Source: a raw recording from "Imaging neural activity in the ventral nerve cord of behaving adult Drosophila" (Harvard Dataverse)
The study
The authors open the dorsal thorax of tethered adult female flies and use two-photon imaging to record nerve cord neurons while the fly moves on an air-supported ball.

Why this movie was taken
One whole trial of many, collected to learn when Moonwalker Ascending Neurons (MANs), whose natural activity was unknown, are active. Left: x-z cross-section of the neck connective, cutting axons; the line labels a dorsal and a ventral pair, but spots are not individually identified and may include other axons. Cyan: GCaMP6s (calcium); red: tdTomato (activity-independent); white: both. Shifts or changes shared by both colours suggest tissue motion, which is not corrected. 0.104 µm/px horizontally; depth scale unknown; left/right of the fly unrecorded. Right: infrared side view of fly and ball, black where video is missing (it covers 0.7-217.3 s); yellow is a computed tint marking pixels that moved. 300 frames, 0.727 s apart, 0-217.3 s; each is a smoothed mean of 2 scans with one camera snapshot, so steps and walking direction are not resolved. Behaviour is spontaneous; no air puff was detected. No control group.

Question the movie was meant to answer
Does calcium in any labelled axon change relative to tdTomato during the trial, and is any change related to what the fly does?

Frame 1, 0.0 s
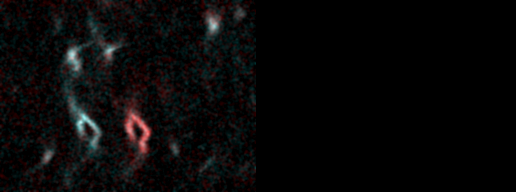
The neck connective carries all the axon traffic between the fly's brain and its leg- and wing-controlling nerve cord, and here it is cut optically across. Moonwalker Ascending Neurons send signals up it to the brain. In other work, activating them helped drive backward walking, probably by suppressing forward walking, but when they fire naturally is unknown. Spiking opens voltage-gated calcium channels, and GCaMP6s brightens as it binds the calcium that enters, over a fraction of a second, and fades over a second or more. tdTomato ignores calcium, so a rise in GCaMP6s alone would suggest activity, while a change in both suggests tissue movement. The trial asks whether such rises accompany the fly's spontaneous behaviour.

Two ring-shaped profiles lie side by side, one richer in GCaMP6s and the other dominated by tdTomato. Nearer the top, two compact profiles joined by a faint process carry both markers, and weaker spots lie around them. These may include the two MAN pairs, but other axons could contribute. The mismatch between the rings could reflect different calcium or simply unequal expression of the two proteins, so this single frame gives a starting ratio, not evidence of firing. The fly's behaviour is unknown, because its video has not begun.

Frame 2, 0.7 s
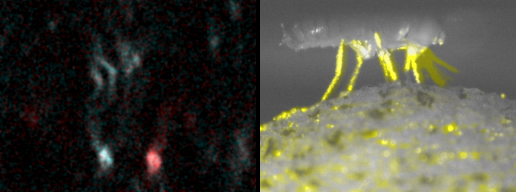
The fly is moving its legs in the first available view: a hind leg and the front legs have swept through space, while only part of the ball's texture is marked as moving, so the ball is turning modestly at most. One snapshot cannot give walking direction or show when movement began. The neck connective is moving too. Both lower profiles shift together, sideways by about 2 µm and deeper, and the upper profiles become fainter and smeared in both markers. Leg and body muscle contractions probably tug on the nerve cord and connective, carrying axons through the imaging plane.

No axon shows a clear GCaMP6s rise over tdTomato. The GCaMP6s-rich lower profile looks more balanced between the markers, if anything, while its neighbour stays tdTomato-dominated during movement, favouring unequal expression over a brief calcium difference. The rings described earlier are now compact spots, so they were probably axons distorted by motion during scanning rather than true hollow profiles.

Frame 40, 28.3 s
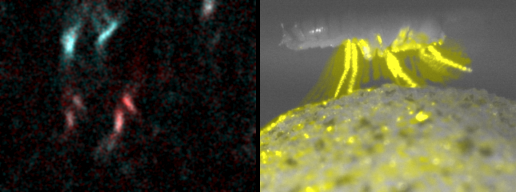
The upper axons, probably the dorsal MAN pair, gain calcium when the fly moves and lose it when the fly stops. Both lean toward tdTomato by 2.9-3.6 s, after a brief stand, and toward GCaMP6s by 8.0 s with the legs and ball moving. The excess already weakens by 10.9 s during movement, then falls well below balance while the ball is still from 13.1 to 16.7 s and only the front legs work, probably grooming. Movement resumes at 17.4 s with both axons still low; they pass balance by about 19.6 s and are strongly GCaMP6s-dominated by 22.5-25.4 s. Here the calcium rise follows movement onset by about two seconds, although slow GCaMP6s and averaged scans add delay.

The lower pair, probably ventral MANs, changes too. The tdTomato-rich member turns nearly balanced between 0.7 and 1.5 s, as the fly stands with hardly any leg movement, and stays so until about 3.6 s while its partner loses GCaMP6s. This opposite change shows their mismatch is not simply unequal expression. Both then dim in GCaMP6s during the 13-17 s stop and recover with movement, less strongly than the upper pair.

Split, kinked profiles fit continued tugging on the connective.

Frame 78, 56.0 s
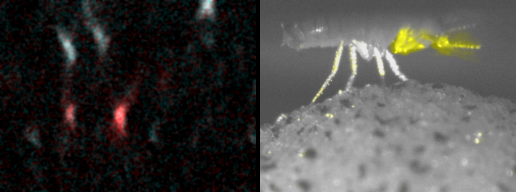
The upper axons, probably the dorsal MAN pair, again gain and lose calcium together, and here they lose it even while the fly keeps moving. Their GCaMP6s excess weakens by 30-33 s, is stronger at 34-35 s, then falls steadily from 39 s to clear tdTomato dominance at 43.6 s, although the legs and ball move continuously from 36.4 s. It is back within about 1.5 s, strong by 45.1 s, as ball movement becomes slower and broken. It stays strong to 51.6 s, including 49.4 s when the ball nearly stops, then fades from 52.3 s with the ball still turning and is only slight at 56.0 s.

The ball is still and the front legs work, probably grooming, at 34.9-35.6 s and again from about 55.3 s. The first pause is too short to lower calcium much. The neurons therefore do not simply report leg movement or ball speed; they may follow particular phases of walking. Without walking direction, a backward-walking link remains untested.

The lower pair stays tdTomato-leaning. One member is closest to balance around 40.7-44.3 s, just as the upper pair is falling, so a shared shift of the tissue does not explain the upper decline.

The lower axons become single compact spots once the ball stops, supporting the idea that vigorous leg movement distorts the connective.

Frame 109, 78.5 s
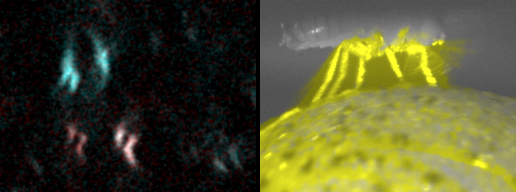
The upper axons, probably the dorsal MAN pair, follow the fly's alternation between rest and movement closely here. They fade after the ball stops at about 55 s and are faint and tdTomato-dominated by 59-61 s, with the legs nearly motionless. Both are still low in the first moving frame at 61.8 s, lean toward GCaMP6s by 62.5 s and are strong by 63.2 s, so no calcium rise is seen ahead of movement. The excess slips from 64.7 s, is near balance during the stop at 66.2-66.9 s, and is strong again from 69.8 to 78.5 s with renewed movement. This strengthens the link with leg activity, although 43.6 s remains an exception.

The lower axons also reach their most tdTomato-dominated state so far during the rest, then regain GCaMP6s during the later movement; the brighter one comes close to balance at 76-78.5 s. Their calcium probably follows activity too, more weakly and slowly than the upper pair's.

During the rest the fly's proboscis extends and retracts beneath the head (out at 58.9 s, in at 59.6 s, out again at 60.3 s). The axons form one clean set when it is out and are shifted by nearly 3 µm and doubled when it is in. Proboscis movement is therefore the likely source of these tugs, since the legs are still.

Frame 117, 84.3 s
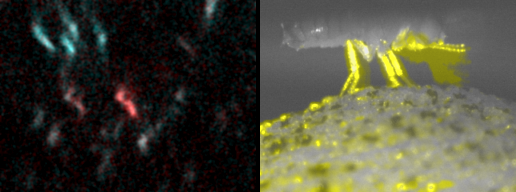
The upper axons, probably the dorsal MAN pair, keep their calcium high through all of this leg activity. GCaMP6s dominates both in every frame, including 80.7 s, when the legs move but the ball barely does. Ball rotation at that instant is therefore not required, although GCaMP6s decays slowly enough to bridge a short pause. A slight paling at 83.6 s does not persist. In the last sample the ball moves only modestly and a front leg is stretched forward off it, perhaps reaching or starting to groom.

The lower pair goes from near balance to clearly tdTomato-dominated by 82.1-83.6 s, so its modest rise ends while the legs are still moving. Because the pairs diverge, shared tissue motion alone is unlikely to explain the ratios, though different axon stretches could contribute. The connective is still being jolted: axons streak sideways at 79.2 s, and extra upper profiles at 84.3 s are probably repeat images of displaced axons, not additional neurons.

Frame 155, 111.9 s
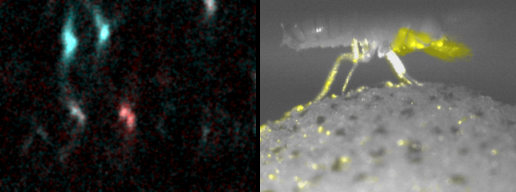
The upper axons, probably the dorsal MAN pair, complete another calcium cycle, both members together. Their GCaMP6s excess fades from 86.5 s and is gone by 90.1 s while the legs still drive the ball, so the decline precedes the stop at 91.6 s, as it did around 43 s. They sink further as the front legs work, probably grooming, and as the fly rests, and are strongly tdTomato-dominated to 100.3 s. Vigorous movement from 100.3 s brings them only near balance for about two seconds; GCaMP6s dominates from 103.2 s and remains strong at 111.9 s, when the ball has just stopped and the front legs move. Slow GCaMP6s decay can explain that last point.

During the rest the proboscis extends and retracts repeatedly (about 95-100 s), and axons are displaced and doubled when it is in. At 97.4 s both lower axons brighten modestly in GCaMP6s, more than in tdTomato, and the brighter one fades over the next two seconds while the upper pair stays low. This is a small but probably real calcium rise without leg movement; a different axon stretch remains possible.

After movement resumes, one lower axon climbs from tdTomato-dominated to GCaMP6s-leaning by 106-109 s and is near balance at 111.9 s. Its partner stays tdTomato-dominated. Blur from the upper axon is a poor explanation, because tissue at the same depth beneath the other upper axon stays dark.

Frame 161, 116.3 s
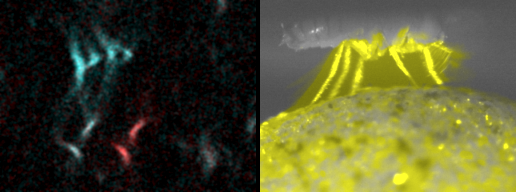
The upper axons, probably the dorsal MAN pair, lose a little calcium during a pause and regain it as whole-body movement resumes. While the hind and middle legs and ball stay still and only the front legs move, their GCaMP6s excess slips slightly between 111.9 and 113.4 s but still clearly dominates. The pause lasts only about two seconds, too short to separate slow GCaMP6s decay from continued firing, so the high signal at 111.9 s need not contradict the walking link. All the legs and the ball are moving by 114.1 s, and the excess is at its strongest so far by 115.6-116.3 s.

One lower axon also leans toward GCaMP6s, most clearly at 114.8 s, then moves back toward balance, while its partner stays tdTomato-dominated. Its paired images are probably the same axon captured at two positions as movement tugs the connective; both share the shift, making a modest calcium rise plausible, though a different axon stretch remains possible.

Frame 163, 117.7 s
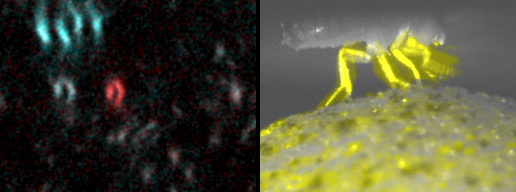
The upper axons, probably the dorsal MAN pair, hold their calcium high through this bout of leg activity. GCaMP6s dominates both members at every sample, and its slight apparent paling at 117.0 s does not persist. The fly changes what its legs are doing: all the legs and the ball move at 116.3-117.0 s, but by 117.7 s the front legs are off the ball and sweeping ahead of the body while the other legs and the ball still move, perhaps a reach or the start of grooming. The signal may reflect continued firing or slow GCaMP6s decay, so this change says little about walking phase.

The connective is being tugged hard. The four upper streaks at 117.7 s are probably two axons imaged twice, and one mixed-ratio lower profile at 117.0 s is probably the two lower axons overlapping after displacement. Matching rings return in both lower axons, supporting motion distortion. One stays near or slightly above balance, well above the strong tdTomato dominance it showed at rest, so its calcium is probably still raised; its partner stays tdTomato-dominated.

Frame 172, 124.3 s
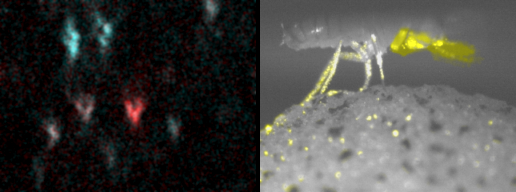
The upper axons, probably the dorsal MAN pair, keep their calcium high as the fly goes from vigorous leg movement to front-leg activity alone. GCaMP6s dominates both members in every sample. All the legs and the ball move strongly at 119.2-122.8 s with only a brief easing at 122.1 s, the ball slows at 123.5 s, and it is still at 124.3 s while the front legs work ahead of the body, probably grooming. The stop is less than a second old, so the persisting signal is expected from slow GCaMP6s decay and says nothing yet about firing during grooming.

The front-leg sweep at 117.7 s was not the start of sustained grooming, because the front legs are back on the ball by 119.2 s.

The lower pair shows no calcium rise: one axon drifts from near balance to tdTomato-leaning, and its partner stays tdTomato-dominated. Their matching V shapes at 124.3 s suggest that front-leg or unseen body movement still tugs the connective.

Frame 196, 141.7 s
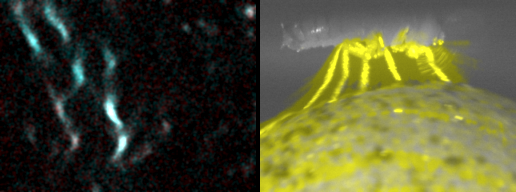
One lower axon, probably of the ventral MAN pair, shows the trial's strongest calcium rise, and it starts in a near-pause. The axon is tdTomato-dominated through 140.3 s. At 141.0 s its two successive images differ, one tdTomato-rich and the next intensely GCaMP6s-rich, so the change takes less than a second. The hind and middle legs are then almost planted, the ball barely turns and the front legs move; by 141.7 s all the legs and the ball move and the axon stays GCaMP6s-rich. Its partner also rises, from tdTomato-leaning to balance, so both ventral axons probably respond, one much more strongly. Motion alone cannot explain a change between two images of one axon, though a different stretch in the plane remains possible. The same axon had also paled toward balance as the fly stood at 1.5 s. Its usual tdTomato dominance therefore partly reflects low calcium, not simply unequal expression.

The upper pair's GCaMP6s excess fades after the 124.3 s stop and stays weak through 129.4 s, briefly below balance at 128.7 s, despite vigorous movement. It returns by 130.9 s as the ball slows, stays strong through the short stop at 135.2-135.9 s, weakens at 138.8 s during movement, and is strong again from 140.3 s. Upper calcium thus does not track ball movement moment by moment.

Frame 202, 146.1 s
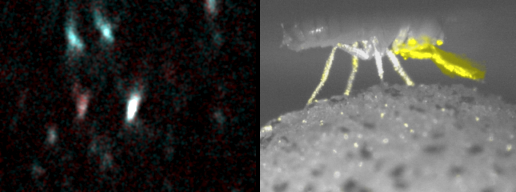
The lower axon that rose at 141.0 s keeps high calcium for about five seconds. Its GCaMP6s is at the top of the display range for most of 141.0-146.1 s, so its paler look from 143.9 s does not establish a fall. It is nearly white at 146.1 s because tdTomato is near the top too. No clear recovery is visible before the ball stops. Its partner stays near balance through 144.6 s, then slips to tdTomato-leaning at 145.4-146.1 s as the ball slows.

The upper axons, probably the dorsal MAN pair, stay GCaMP6s-dominated throughout, even at 145.4-146.1 s, when the ball slows to a standstill and the front legs work ahead of the body, probably grooming. As after earlier stops, slow decay could explain this. The difference between the two lower axons argues against a purely shared motion effect, even as a large tug at 144.6 s images both pairs twice.

All the legs and the ball move through most of this period. Because similar walking-like activity earlier came without this response, walking in general is not enough to drive it.

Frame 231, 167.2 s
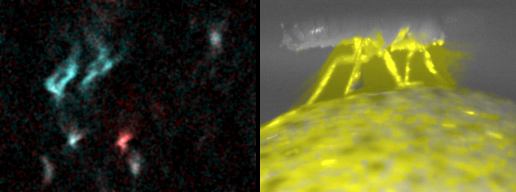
The upper axons, probably the dorsal MAN pair, pass through two more cycles of falling calcium at rest and high calcium during walking-like activity. After the stop at 146.1 s they fade smoothly, passing balance by about 148 s and leaning clearly toward tdTomato by 149.7 s, while the ball stays still and the front legs still work, probably grooming. Their ratio falls with a time constant of about three seconds. The legs and ball move again at 151.2 s with both axons still low; GCaMP6s dominates by 151.9 s and through 159.2 s. It is still high on a newly still ball at 159.9 s, falls near balance by 163.5 s during continued front-leg activity, then is strong from 166.5 s with vigorous movement. Repeated smooth falls favour slow decay after stopping over sustained firing during grooming.

The strongly active lower axon recovers after the stop, fading from nearly white at 146.8 s to tdTomato-dominated by 149.7 s. Both later bouts bring it no comparable rise, so walking in general is not what drove it. Its partner falls to strong tdTomato dominance by 150-151 s, regains GCaMP6s with each bout and leans slightly toward GCaMP6s at 167.2 s, so it probably follows movement more as the upper pair does.

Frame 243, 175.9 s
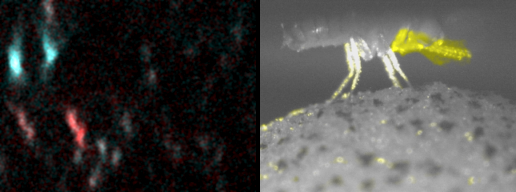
The upper axons, probably the dorsal MAN pair, hold their calcium high through a bout of leg activity and into its end. GCaMP6s dominates both members throughout. All the legs appear to drive the ball at 167.2-173.7 s, except for a momentary stop at 170.8 s that leaves no mark on calcium. The ball slows by 175.2 s, and by 175.9 s the hind and middle legs are planted on a nearly still ball while the front legs work ahead of the body, probably grooming. The ball stopped so recently that slow GCaMP6s decay could sustain this signal, as after earlier stops.

The lower axon that leaned toward GCaMP6s at 167.2 s fades step by step over about two seconds, reaching tdTomato-leaning by 169.4 s although the legs keep moving. That smooth course fits a small calcium transient better than a single jump of the imaging plane, though a plane change cannot be excluded. Its partner stays tdTomato-dominated. The tdTomato-rich tip on an upper axon at 174.4 s is probably a displaced lower axon overlapping it, because leg movement is still tugging the connective.

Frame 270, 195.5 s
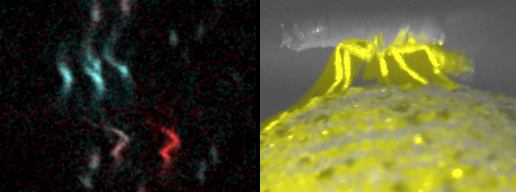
The upper axons, probably the dorsal MAN pair, go through the trial's longest low-calcium period so far, about 14 s, then recover once walking-like activity resumes. GCaMP6s falls smoothly after the stop, just past balance by 178.8 s, and both axons are tdTomato-dominated by 182.4 s, though the front legs are still working, probably grooming. They stay at their floor through 184-191 s, when the legs are still. This again favours slow decay after stopping over firing during grooming.

At 191.9 s several legs and the ball start to move and both axons remain low; they pass balance by 193.4 s and are GCaMP6s-dominated by 195.5 s. In this bout, then, a detectable calcium rise follows movement onset by one to two seconds.

One lower axon rises over the same interval, from strongly tdTomato-dominated at 191.9 s to balance by 194.8-195.5 s, probably a calcium rise in step with the upper pair; its partner stays tdTomato-dominated.

Between about 184 and 191 s the proboscis repeatedly extends and retracts while the legs stand still. The axons form single images in most frames with it fully out and are displaced by up to about 5 µm and doubled when it pulls in, as at 187.5 and 189.0 s. The proboscis is therefore the likely main source of non-leg tugging on the connective; the abdomen tip also moves slightly at 189.0 s.

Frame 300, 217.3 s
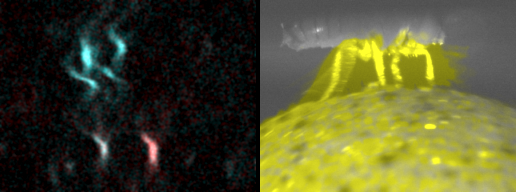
The upper axons, probably the dorsal MAN pair, end the trial as they spent much of it, with high calcium during walking-like activity. GCaMP6s stays strong at 199.1 s, when the ball is still and the front legs work ahead of the body, and at 202.8 s with renewed vigorous movement. From 204 s the fly mostly pauses, with front-leg work broken by short leg and ball movements; the excess falls through 206.4 s to slightly below balance at 208.6 s. Movement resumes at 209.4 s, and GCaMP6s dominates again from 210.0 to 217.3 s as the legs drive the ball. Slow decay after stopping still fits.

The lower axons follow with smaller changes. Both are strongly tdTomato-dominated around 208-209 s. One gains GCaMP6s steadily from 210 s and reaches balance by 214.5-217.3 s; its partner pales from about 215.2 s. The first axon's smooth rise alongside the upper pair makes a calcium change more likely than a plane shift, though the trial ends before its decay can be seen.

Overall, the upper pair's calcium probably follows walking-like bouts, with delays and exceptions, and one lower axon follows them more weakly. The other lower axon's strongest rise, at 141.0 s, began in a near-pause and has no clear behavioural match; backward walking remains untested.

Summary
Moonwalker Ascending Neurons carry signals from the leg- and wing-controlling nerve cord to the brain. Spiking admits calcium, which brightens GCaMP6s but not tdTomato. The upper axons, probably the dorsal MAN pair, repeatedly gained and lost GCaMP6s relative to tdTomato, both members together (r = 0.94). Their GCaMP6s differed roughly eightfold between high and low states while their tdTomato hardly changed. They were usually high while the legs drove the ball (46.5-51.6, 71.2-82.1, 114.8-120.6, 167.2-173.0, 210.0-217.3 s). They faded to tdTomato-dominated during rest or lasting front-leg activity, probably grooming (13-17, 56-61, 92-100, 147-151, 179-191 s). Most falls after stops were smooth, with a time constant of about 3-4 s, as slow indicator and calcium decay predict.

The lower axons, probably the ventral pair, were mostly tdTomato-leaning but also varied. One followed the upper pair more weakly (r = 0.66). The other paled toward balance at 1.5-3.6 s and became intensely GCaMP6s-rich at 141.0 s, fading only after the stop at 146.1 s. Leg movement, and proboscis movement when the legs were still, displaced, split and doubled the axon profiles.

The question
Largely answered for calcium, partly for behaviour. Calcium very probably changes relative to tdTomato in the upper pair: tdTomato stays steady and other labelled spots keep a constant ratio, which motion cannot easily explain. Upper calcium is best matched by ball movement smoothed over the previous few seconds (r = 0.77), and rises follow movement onset by about 1-3 s (17.4, 61.8, 100.3, 191.9 s), so no lead is seen, although slow GCaMP6s and sparse sampling add delay. The link is imperfect: calcium fell during continuous movement at 39-43.6, 86.5-90.1 and 125.8-128.7 s. One lower axon shows smaller movement-related changes. The other's rise at 141.0 s is convincing but began in a near-pause and has no distinctive behaviour. Two other flies of this data set (1 and 5) support caution: their upper axons could fall or stay low during long ball movement, for about 33 s in fly 5. In fly 2 the labelled axons rose with movement. Unresolved walking direction leaves any backward-walking role untested, and uncertain axon identities and no GCaMP-free control cannot establish cause.

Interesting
1. The upper axons sometimes lost calcium during unbroken leg and ball movement and recovered as it became broken (43.6 to 45.1 s, 128.7 to 130.9 s). They may report a particular kind of movement, such as starts, pushes or changes of direction, rather than walking itself. In other work many ascending neurons encode behavioural states, and activating moonwalker ascending neurons affects behavioural persistence (PMC10076225). Confidence is low to moderate. Unaveraged scans with ball tracking would test this.

2. One lower axon rose as the fly stood at 1.5 s and in a near-pause at 141.0 s, and both lower axons brightened slightly at rest at 97.4 s. The ventral pair may partly report posture or something one-sided, such as turning intent. Confidence is low, since events are few and different axons or stretches may have entered the plane. Single-cell labelling with turning and posture measurements would test this.

3. With the legs still (58.9-61, 95-100, 184-191 s) the proboscis extended and retracted repeatedly, and the axons shifted by about 3-5 µm between the two positions. Proboscis or foregut movement probably strains the connective. Trains of proboscis extensions are known from deep rest in flies (PMC10076225). Confidence is moderate to high for the coincidence, lower for the mechanical route. Tracking proboscis length against tdTomato displacement would test it.

